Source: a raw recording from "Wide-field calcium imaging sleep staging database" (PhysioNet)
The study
A collection of widefield GCaMP recordings from 12 mice at 16.81 Hz, scored by the authors in 10 s epochs as wake, NREM, REM or artefact, for work on sleep staging.

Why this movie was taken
It is one minute of one recording from live mouse Ms1, picked to include a change of state if there was one, not for anything it shows; it may be uneventful. The authors scored 0-30 s as REM sleep and 30-60 s as awake. No stimulus is mentioned; the exact genotype is not given. The single grey panel shows the whole dorsal cortex, front apparently up. GCaMP reports calcium: mid-grey is baseline, white +3.0%, black -3.0%; outside the brain is also black. There are 504 frames over 60 s (about 0.12 s each), each the mean of 2, enlarged 4-fold. Scale is not recorded. Single cells are not resolved. The whole-brain mean appears to have been removed, so shared slow waves are hidden and regions can look opposed. Contrast is fixed within this movie but differs between movies. No regions are labelled.

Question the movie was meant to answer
How does the spatial pattern of cortical calcium signal vary over this minute, and does it differ between the epochs scored as REM sleep and as awake?

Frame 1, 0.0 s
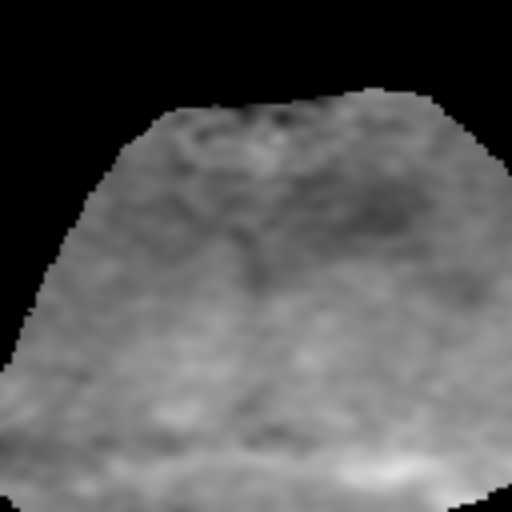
Neurons across the mouse's dorsal cortex carry GCaMP, which fluoresces more when calcium enters during spiking and synaptic drive, so each patch reports the pooled activity of many cells and their processes. Front to back, the field should take in frontal and motor, somatosensory, retrosplenial and visual cortex. Thalamic input, long-range and callosal connections tie these areas together, while brainstem and forebrain cholinergic and monoaminergic systems set their state. In REM sleep, from other work, cholinergic tone is high and noradrenergic and serotonergic neurons are nearly silent, leaving cortex activated but the body atonic; waking restores monoamines, movement and sensory input. This minute, scored as REM and then wake, lets us ask whether that switch redistributes cortical activity.

The cortex begins in scored REM with a modest front-to-back imbalance. Calcium is below baseline in anterior cortex, most strongly in a patch of one hemisphere, probably motor or neighbouring somatosensory cortex, with a weaker counterpart opposite. Medial and posterior cortex sits slightly above baseline, probably including retrosplenial and visual areas. With the global mean removed, this shows relative activity, not frontal silence. The brightest strip hugs the posterior margin, where large venous sinuses could contribute a blood-volume signal. One frame cannot identify REM.

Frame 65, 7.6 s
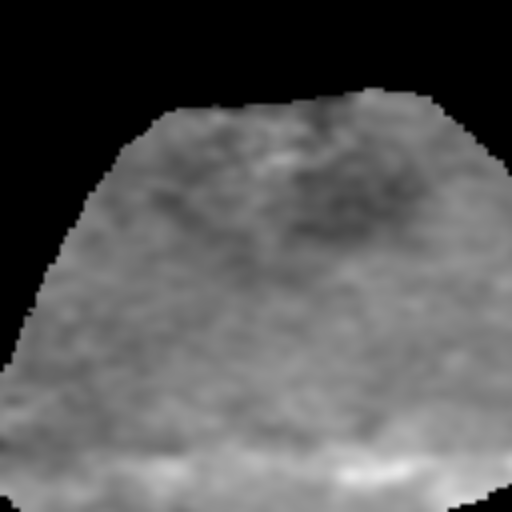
Within scored REM, the cortex keeps its anterior-low pattern while the balance between front and back drifts over seconds. The contrast is strongest near 2.5 s, when anterior cortex is lowest on both sides, about 1.4% below baseline in the deep patch. Medial-posterior cortex, probably retrosplenial and visual, hardly changes then, staying about 0.4% above baseline. The contrast has weakened by 4.5 s as anterior cortex recovers. Posterior cortex then slips down to about 7 s, most clearly in lateral cortex opposite the deep patch, which falls to about 0.45% below baseline. At 7.6 s the patch is only slightly deeper than a second earlier while posterior cortex stays close to baseline, so front and back are not simply mirror images produced by removing the mean.

Other mouse imaging found retrosplenial and visual cortex most active and motor cortex suppressed in REM [PMC9653484], and varying cholinergic or thalamocortical drive could produce this waxing and waning. Blood-volume changes could too: the posterior-margin strip brightens by about 0.2% as the anterior cortex dips at 2.5 s and falls back with it, so part of that dip may be vascular or a slight shift. The patch stays asymmetric, so local circuitry or uneven signal may also matter.

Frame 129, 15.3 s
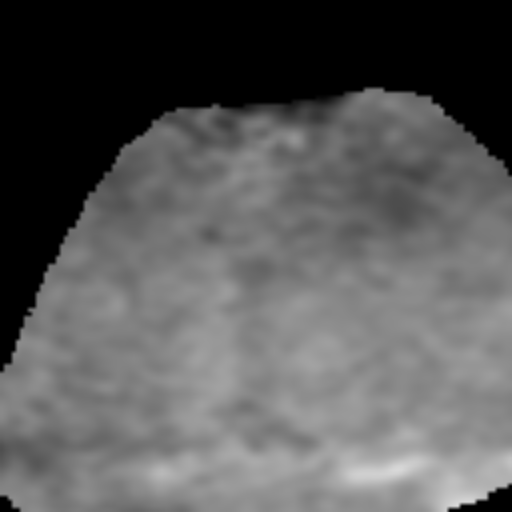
Retrosplenial cortex probably leads a bilateral rise in activity that spreads across posterior cortex, still within scored REM. After the front-back contrast weakens around 9-10 s, calcium climbs from 11 s beside the midline, peaking near 12.5 s as two bands flanking a darker midline, about 1% higher in the hemisphere opposite the deep patch and 0.65% in the other. Lateral posterior cortex follows on both sides by 0.5-0.7%, peaking about half a second later. By 15.3 s the rise has faded only about halfway. In other mouse imaging, transient REM activation often spreads from retrosplenial cortex and is stronger in phasic REM [PMC9653484], so hippocampal-subicular or thalamic drive with callosal coupling is plausible.

The midline gap fits the superior sagittal sinus, which contains no neurons. The frontal midline and frontal cortex fall by about 1% and 0.75% as posterior cortex rises, and the posterior margin dips too. A higher subtracted mean could cause much of that, so the front need not be silenced; rising blood volume could contribute. The anterior patch deepens and sits farther from the midline. REM here therefore includes seconds-long regional episodes rather than one fixed pattern.

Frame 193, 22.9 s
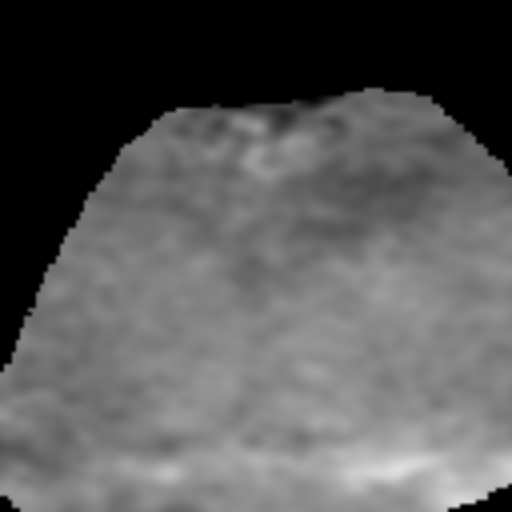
Still in scored REM, the cortex lets the medial surge of 12.8 s subside slowly and unevenly without a second surge. Medial-posterior calcium, probably retrosplenial, returns close to its earlier level opposite the deep patch by 19-20 s. In the deep-patch hemisphere it is still about 0.3% above baseline at 22.9 s, having been near zero before the surge. This slow tail may combine lingering activity with GCaMP decay and a blood-volume response.

A smaller episode interrupts the decline near 16.5-17 s: lateral posterior cortex brightens, most in the deep-patch hemisphere, while the frontal midline and posterior margin dip together. The same partners moved at 12.8 s, so a higher subtracted mean could again lower the sinuses, this time without a new medial rise. Anterior cortex, probably motor, only fluctuates by 0.1-0.2%: a little lower at 18 s, shallower at 19.5-20 s, lower again at 22 s. These small changes show no steady rhythm, so they do not establish paced cholinergic or thalamocortical drive.

The mottled spot at the frontal midline changes from frame to frame, which suggests vessels or slight motion. Nothing yet signals waking.

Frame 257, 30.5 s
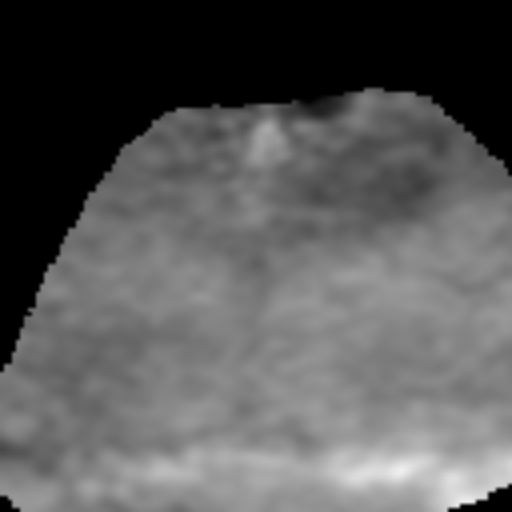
The cortex crosses the scored REM-to-wake boundary at 30 s without an obvious reorganization: at 30.5 s anterior cortex is still low and the more posterior areas are near or above baseline, much as through the preceding 10 s. Scoring uses 10 s epochs, so the animal's actual arousal need not fall exactly at 30 s, and mean removal would hide a cortex-wide rise as monoamines return. Nor is there any sign that the brain is shifting beneath the sinuses, consistent with muscle atonia still holding.

Before that, the anterior deficit, probably over motor cortex, only drifts. The deep patch stays near 0.9% below baseline to 25.5 s, eases to 0.7% by 28 s and returns to 0.9% at 30.5 s. The opposite anterior cortex is shallowest at 25.5-26.5 s, about 0.3% below baseline, then deepens to 0.5%. Lateral cortex behind the border in the deep-patch hemisphere, probably somatosensory, rises by about 0.2% between 24.5 and 29 s, while medial cortex holds nearly steady. Thalamocortical drive may be shifting modestly toward lateral areas, though mean subtraction and blood volume could produce changes this small.

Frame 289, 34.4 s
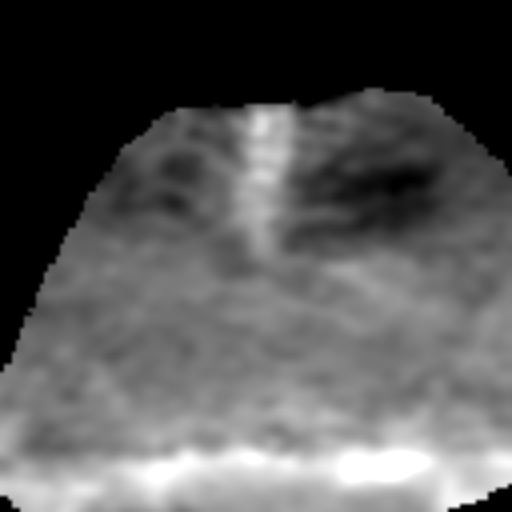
The cortex and its surface vessels shift abruptly about 3 s into scored wake, the first plausible sign of the state change. Until 33.0 s the anterior deficit only fluctuates. From about 33.3 to 33.9 s both anterior areas, probably motor cortex, fall together, by about 1% in the hemisphere with the persistent patch and 0.5% opposite, and they remain low at 34.4 s. The frontal midline and posterior margin brighten together, probably along the superior sagittal and transverse sinuses. A thin dark line appears in front of the margin at the midline by 33.7-33.9 s.

Because sinuses contain no neurons, their rise is unlikely to be local calcium. A fall in the brain-wide mean would lift them after subtraction, but a new dark-and-bright edge fits tissue moving beneath them, so awakening movement is the better explanation. In other recordings of this mouse the same anterior patch darkens when these sinus edges appear. Arousal could add changes in cortical activity or vessel tone. The deepening therefore does not establish motor-cortex silencing, which would be surprising if the mouse were moving: in other mice motor cortex is most active in wake [PMC9653484].

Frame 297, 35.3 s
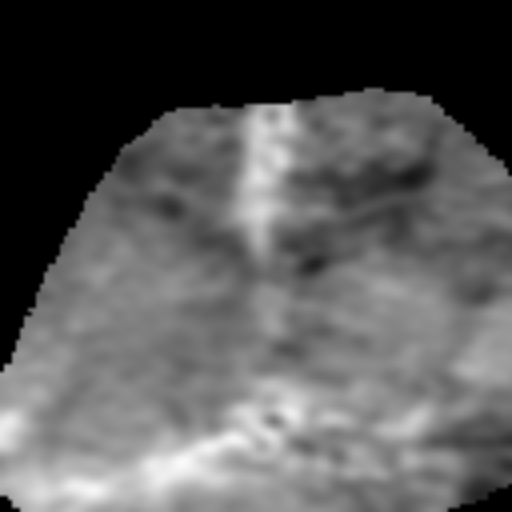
The mouse is probably moving, so the muscle atonia of REM seems to have ended, and its cortex is shifting slightly beneath the surface vessels. Between 34.5 and 34.7 s, the bright posterior margin of the hemisphere with the deep patch drops to about half its brightness and breaks into mottled light and dark edges, also where the sinuses probably meet; by 35.3 s it is close to baseline. That first step, within about 0.15 s, is too abrupt for blood volume and hard to explain by calcium decay, but fits displaced vessel edges. In other mouse work, abdominal muscle contraction moves the brain through venous pressure.

One hemisphere's margin falls while the other's stays bright, which a change in the brain-wide mean could not do. The deep anterior patch weakens, deepens at 35.0 s, then breaks into streaks by 35.3 s, so part of its depth may also be displacement. Lateral cortex in that hemisphere brightens more gradually while the corner behind it darkens; sensory activation on waking is possible, but motion cannot be excluded.

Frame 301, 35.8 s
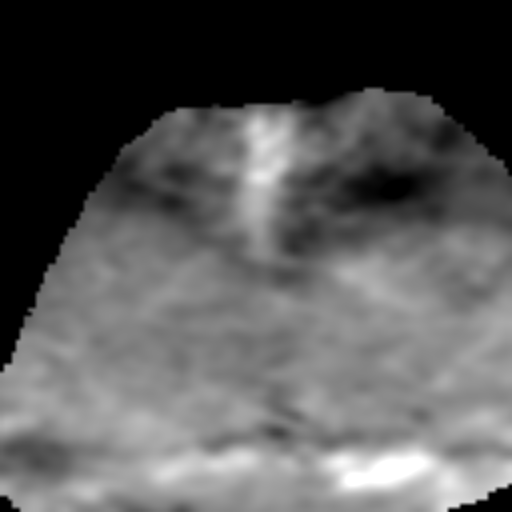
The mouse is probably still moving, and its brain seems to swing back the other way rather than settle. Between 35.4 and 35.5 s the posterior imbalance reverses: the dark corner behind the deep-patch hemisphere clears while the opposite corner darkens. This step of about 0.1 s fits a tilt or sideways shift beneath the sinuses better than calcium or blood flow. The margin of the deep-patch hemisphere then brightens until 35.8 s, with a thin dark rim in front of it, as expected if the transverse sinus edge is displaced.

The lateral brightening in that hemisphere fades over the same interval, which weakens the sensory-activation reading. The anterior patch regains its compact form and deepens from 35.5 s, and the opposite anterior cortex darkens too. Displacement therefore probably broke up an underlying anterior low rather than creating it. Its depth still tracks the margin's brightening, so motion or mean subtraction may exaggerate it.

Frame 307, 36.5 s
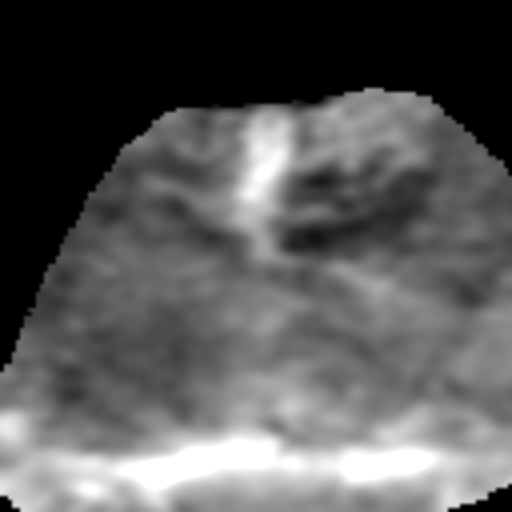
The mouse probably keeps moving in bursts, and its brain now jerks front to back or up and down, not only sideways. Both halves of the posterior margin brighten by 36.0 s and fade by 36.3 s. They then collapse to a dark rim at 36.4 s and brighten beyond the display range by 36.5 s, with the frontal midline dimming and recovering alongside. GCaMP does not normally clear in about 0.1 s, nor does blood volume reverse that fast, so displaced transverse and sagittal sinuses remain the better explanation.

Cortex opposite the deep-patch hemisphere darkens, rebounds at 36.4 s and falls furthest at 36.5 s, probably as mean subtraction offsets the bright margin or as tissue shifts, not because its neurons fall silent. The anterior patch breaks up at 36.0 s, is compact again at 36.4 s and streaked at 36.5 s. Its reappearance when the margin is dimmest corrects my earlier claim that its depth tracks margin brightness, and supports an underlying anterior low.

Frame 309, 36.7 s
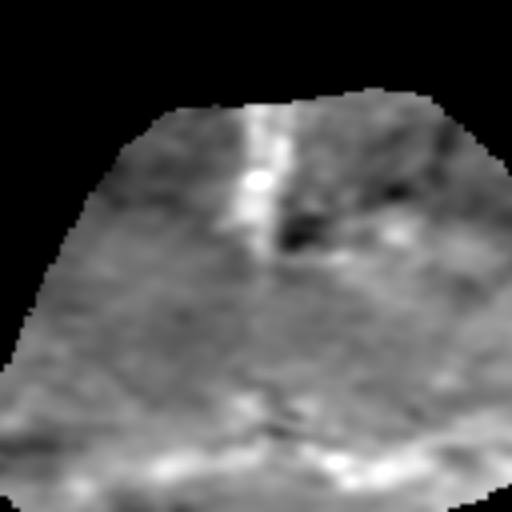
The mouse's brain probably rebounds from the last jerk without yet settling. The posterior margin falls from beyond the display range to near baseline by 36.6 s, then partly brightens again on both sides by 36.7 s. The frontal midline stays bright throughout, so the superior sagittal sinus region no longer follows the transverse sinuses. A change in the subtracted mean would move both together, so a local tilt or shift is likelier.

Cortex opposite the deep-patch hemisphere recovers toward baseline as the margin collapses, then dims slightly as it returns. This supports a mean-subtraction or motion effect rather than a brief neuronal silence. Its posterior corner darkens instead, as a displaced vessel edge could.

The broad anterior low shrinks within about 0.1 s to a spot beside the midline and a smaller lateral one, which gains a bright partner behind it by 36.7 s. Such pairing suggests displaced vessels, so the patch's recent extent and depth are weaker evidence of low motor-cortex activity than I suggested.

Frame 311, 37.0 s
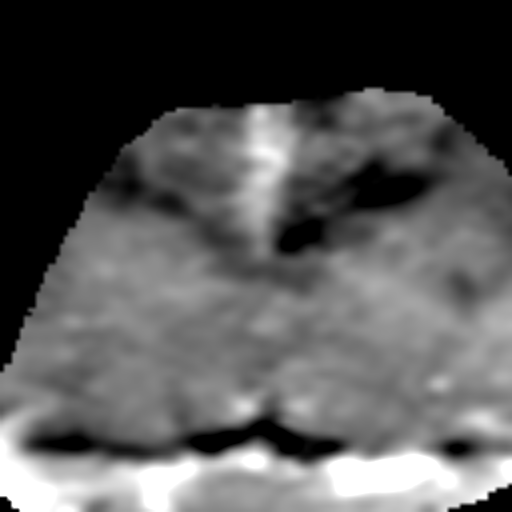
The mouse is probably still moving, and its brain makes another strong, mainly front-to-back or vertical shift. A dark rim opens in front of the posterior margin by 36.9 s, first near the midline and in the corners. By 37.0 s it runs along most of the margin, which now exceeds the display range on both sides. This paired, largely bilateral edge fits transverse sinuses displaced relative to the skull, not a surge in visual cortex. The frontal midline dims slightly meanwhile.

Most cortex between these edges stays near or slightly above baseline despite the bright margin, so mean subtraction alone is a weaker explanation for the opposite hemisphere's dimming at 36.5 s.

The anterior low regrows within 0.3 s, laterally first, into a V whose arms span both hemispheres and meet behind the frontal midline. Motor cortex could contribute, but the thin, edge-like opposite arm suggests displaced vessels or, if the skull is intact, its coronal suture. Any neuronal difference between REM and wake remains unreadable here.

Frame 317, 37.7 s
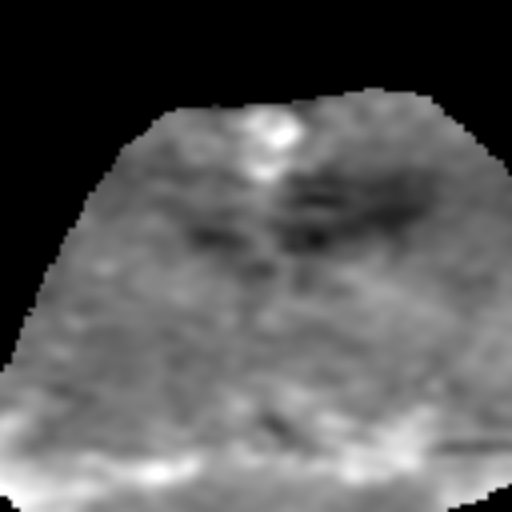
The mouse has probably stopped jerking for the moment, and its brain settles back beneath the skull in two phases. The dark rim in front of the posterior margin mostly clears by 37.1 s and is nearly gone by 37.2 s, too fast for calcium or blood flow but expected as displaced transverse sinuses return. The margin then fades more slowly, falling mostly within the display range by 37.7 s, which could reflect tissue creeping back, venous volume readjusting or GCaMP decay.

With motion reduced, the anterior low fills out from a V into a broad patch by 37.2 s and holds for about half a second, with a weaker opposite arm. Relatively low motor-cortex activity is again plausible, although its streaks still suggest vessels. The cortex resembles late scored REM only in part: frontal cortex ahead of the patch has lost most of its REM deficit, and posterior-medial cortex, slightly above baseline in late REM, is now below it, most clearly opposite the patch. Waking may be starting to redistribute activity, or the brain has not returned to its earlier position. The frontal midline contracts forward and brightens at 37.7 s while the posterior margin fades, so a shared mean shift explains it poorly.

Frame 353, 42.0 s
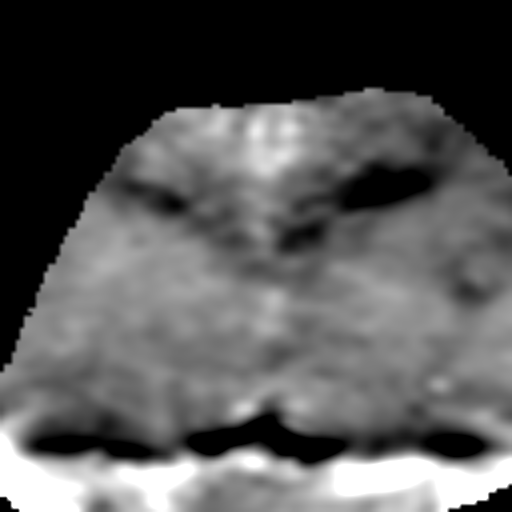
The mouse probably stays still for nearly 4 s, and in this first quiet wake its cortex is already moving away from the balance of late REM. Frontal cortex ahead of the patch, below baseline throughout REM, rises steadily to about 0.5% above it by 41.4 s. Posterior-medial cortex opposite the patch, probably retrosplenial and visual, sinks to about 0.6% below. The patch itself, probably over motor cortex, stays low with a weaker opposite arm, but becomes sharply bounded and shallower, from about 1.5% below baseline at 38 s to 0.9% at 41.4 s. Frontal activation with weaker retrosplenial drive would match other mice, where motor cortex is most active in wake and retrosplenial cortex in REM [PMC9653484]. Blood volume is a strong alternative, because arterioles constrict within a few seconds on waking from REM [PMC7758068]; a small lasting displacement is another.

From 41.6 s the mouse moves again. By 42.0 s its brain has shifted as at 37.0 s: a dark rim opens in front of a saturated margin, peaking where the sinuses probably meet, and the anterior low sharpens into a V. This repeated geometry suggests a stereotyped displacement, so the sudden deepening says little about neurons.

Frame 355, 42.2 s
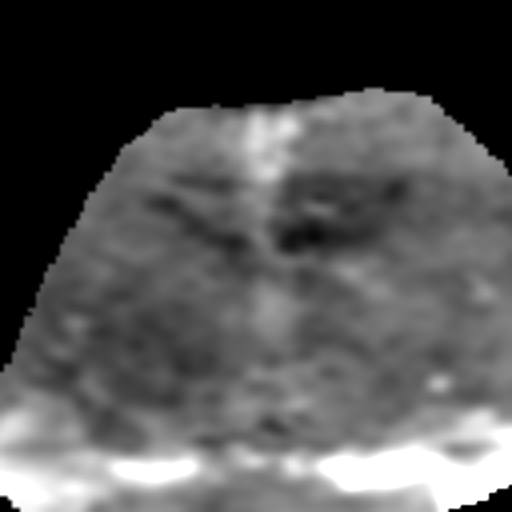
The mouse is probably still in this movement, and its brain recoils unevenly. Opposite the deep-patch hemisphere, the dark rim before the posterior margin clears by 42.1 s. At the midline and along the deep-patch side it lasts until then and is nearly gone by 42.2 s. That sequence, and the margin fading more on the side that cleared first, suggest the brain tilts or rotates beneath the transverse sinuses. The stereotyped shift I proposed at 42.0 s therefore does not extend to the recoil, which was more even at 37.1 s.

Posterior cortex on the first-clearing side, probably including visual areas, was already about 0.6% below baseline before the movement. It lifts to baseline during the shift, plunges to about 1.3% below at 42.1 s and stays near 1.2% at 42.2 s. The swings follow the displacement too closely for neuronal silencing, and mean subtraction would not favour one hemisphere, so tilt probably deepens a low that already existed. Vessel-like spots and streaks appear laterally.

The lateral anterior low breaks up while the part beside the midline deepens at 42.1 s, then softens. Its arms persist, so motor-cortex activity remains unreadable.

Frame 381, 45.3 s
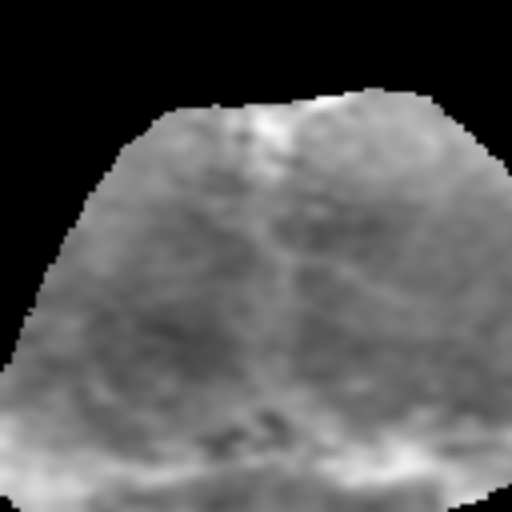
The mouse keeps twitching until about 43.7 s, and as it quietens the front-back reversal of its cortex gathers pace. At 43.1 and 43.4 s the junction of the sinuses darkens briefly beneath a bright margin, a smaller copy of the 42.0 s displacement. The broad anterior low, probably over motor cortex, stays about 1.4% below baseline through these twitches, then fades to about 0.4% by 45.3 s, mostly within 1.5 s. The frontal cortex ahead of it continues to brighten, to about 0.85% above baseline. Because the low fades just as the twitches stop and the margin dims, part of its depth probably belonged to a displaced resting position.

Posterior-medial cortex, probably retrosplenial and visual, stays low opposite the deep-patch hemisphere and by 45.3 s is mildly low on both sides of a lighter midline, roughly the inverse of 12.8 s. It outlasts the twitches, so tilt alone explains it poorly. Frontal engagement and falling retrosplenial drive in wake could produce this shift. Falling blood volume after REM or a small lasting displacement could too. The cortex no longer resembles late REM.

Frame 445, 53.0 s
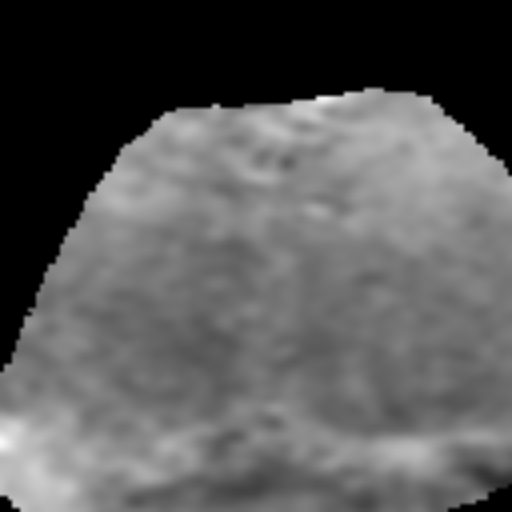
The cortex completes its reversal, and its front-back balance is now roughly opposite to that of scored REM. The anterior low, probably over motor cortex, is only faint in the deep-patch hemisphere at 46.6 s and essentially gone by 47.8 s. By 50.5-53.0 s anterior cortex on both sides sits slightly above baseline. A constant uneven signal cannot explain a low that disappears, but in other recordings of this mouse the same patch darkens during brain displacement, so its outline may mark a spot sensitive to position.

Posterior-medial cortex, probably retrosplenial and visual, stays low, most clearly opposite the old patch, more evenly by 53.0 s. More motor and less retrosplenial activity would match wake against REM in other mice [PMC9653484], though blood volume, which falls on waking from REM [PMC7758068], or a lasting displacement could contribute.

The sinus region keeps changing. Small twitches recur at 48-49 s and from 51.3 to 52.9 s, each darkening the sinus junction as the margin brightens. Between them the margin dims, on the deep-patch side from about 1.8% above baseline at 48 s to near zero at 53.0 s, suggesting slow venous or positional settling. No large jerk appears.

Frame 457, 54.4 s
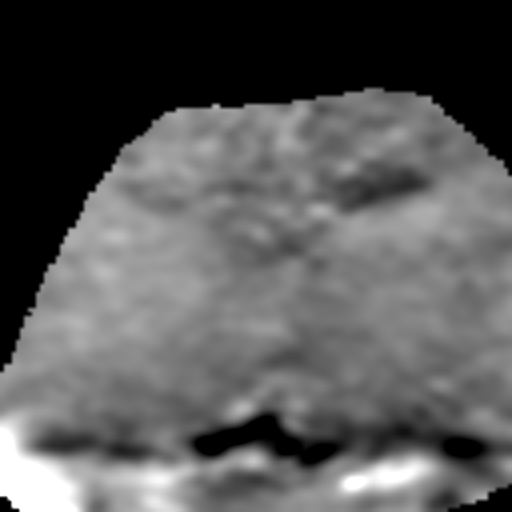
The mouse is probably moving again after its quiet spell, and its brain shifts beneath the sinuses in a small twitch followed by a larger displacement. The midline sinus spot darkens from 53.2 s and is sharpest at 53.4 s, with the margin brighter and a faint anterior dark line, then nearly resets by 53.7 s. By 54.2 s the same features return more strongly, and by 54.4 s a dark rim spans most of the margin, as at 37.0 and 42.0 s.

The anterior low reappears with this shift, within about half a second, as a compact patch in its old hemisphere with a weak opposite arm. Because it scales with the sinus edges, displaced vessels or tissue probably contribute to it. Its loss by 53.0 s could therefore partly reflect a changed resting brain position, which weakens the case for a neuronal wake reversal.

Opposite the old patch, posterior-medial and lateral cortex brighten by about half a percent, while the same areas on the patch side hardly change. Movement-related activation is fast enough in other mouse work, but such a one-sided lift during a jerk fits tilt better, and mean subtraction would not favour one hemisphere.

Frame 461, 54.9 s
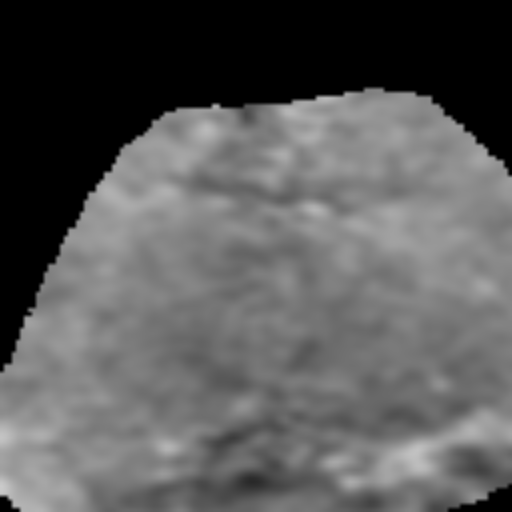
The mouse has probably finished this larger displacement, and its brain slides back beneath the sinuses in the same two phases as at 37.0-37.7 s. The dark rim largely clears by 54.5 s, while the posterior margin stays bright; the margin then fades by 54.9 s, almost completely opposite the old patch and less on its side.

The compact anterior low breaks into streaks by 54.5 s and is reduced to a thin line across both hemispheres by 54.7 s, which remains faintly visible at 54.9 s. GCaMP rarely clears so fast, so this brief return was probably displacement rather than motor-cortex silencing. The line suggests a vessel or bone edge slightly out of register. After 37.0 s, by contrast, the low filled out as the brain settled. The weaker front-back contrast of later wake therefore survives this jerk, though a lasting position change remains possible.

The lateral brightening opposite the old patch also vanishes by 54.5 s, too abruptly for movement-related activation. Both hemispheres dim while the margin is still bright and recover part of the way toward baseline as it fades, which mean subtraction could explain.

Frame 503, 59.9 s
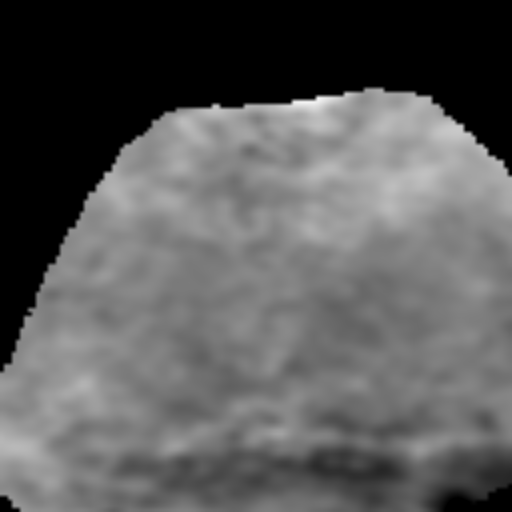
The mouse probably moves twice more, and between the movements its cortex deepens the wake pattern of about 50 s. From 55.2 to 55.8 s the sinus junction darkens repeatedly while the frontal midline and posterior corners brighten, with a dark anterior line; most of this has reset by 56.5 s, as expected of a displaced brain.

Anterior cortex, probably motor, then rises on both sides from about 56.3 s, almost equally, reaching 0.7-0.9% above baseline by 57.9 s while posterior-medial cortex stays slightly low. This precedes the next twitch, at 58.0 s, when the junction darkens and the margin flickers, so that twitch did not cause it. The rise persists to 59.9 s, by then somewhat stronger in the hemisphere that held the low patch. Its growth between jerks favours a real REM-to-wake difference, as in other mice, where motor cortex is most active in wake and retrosplenial cortex in REM [PMC9653484].

However, the once-bright sinus margin is now 0.8-1.4% below baseline, having sunk in parallel. A lasting position or venous-volume change, or subtraction of a higher brain-wide mean, could explain both. One transition cannot settle it.

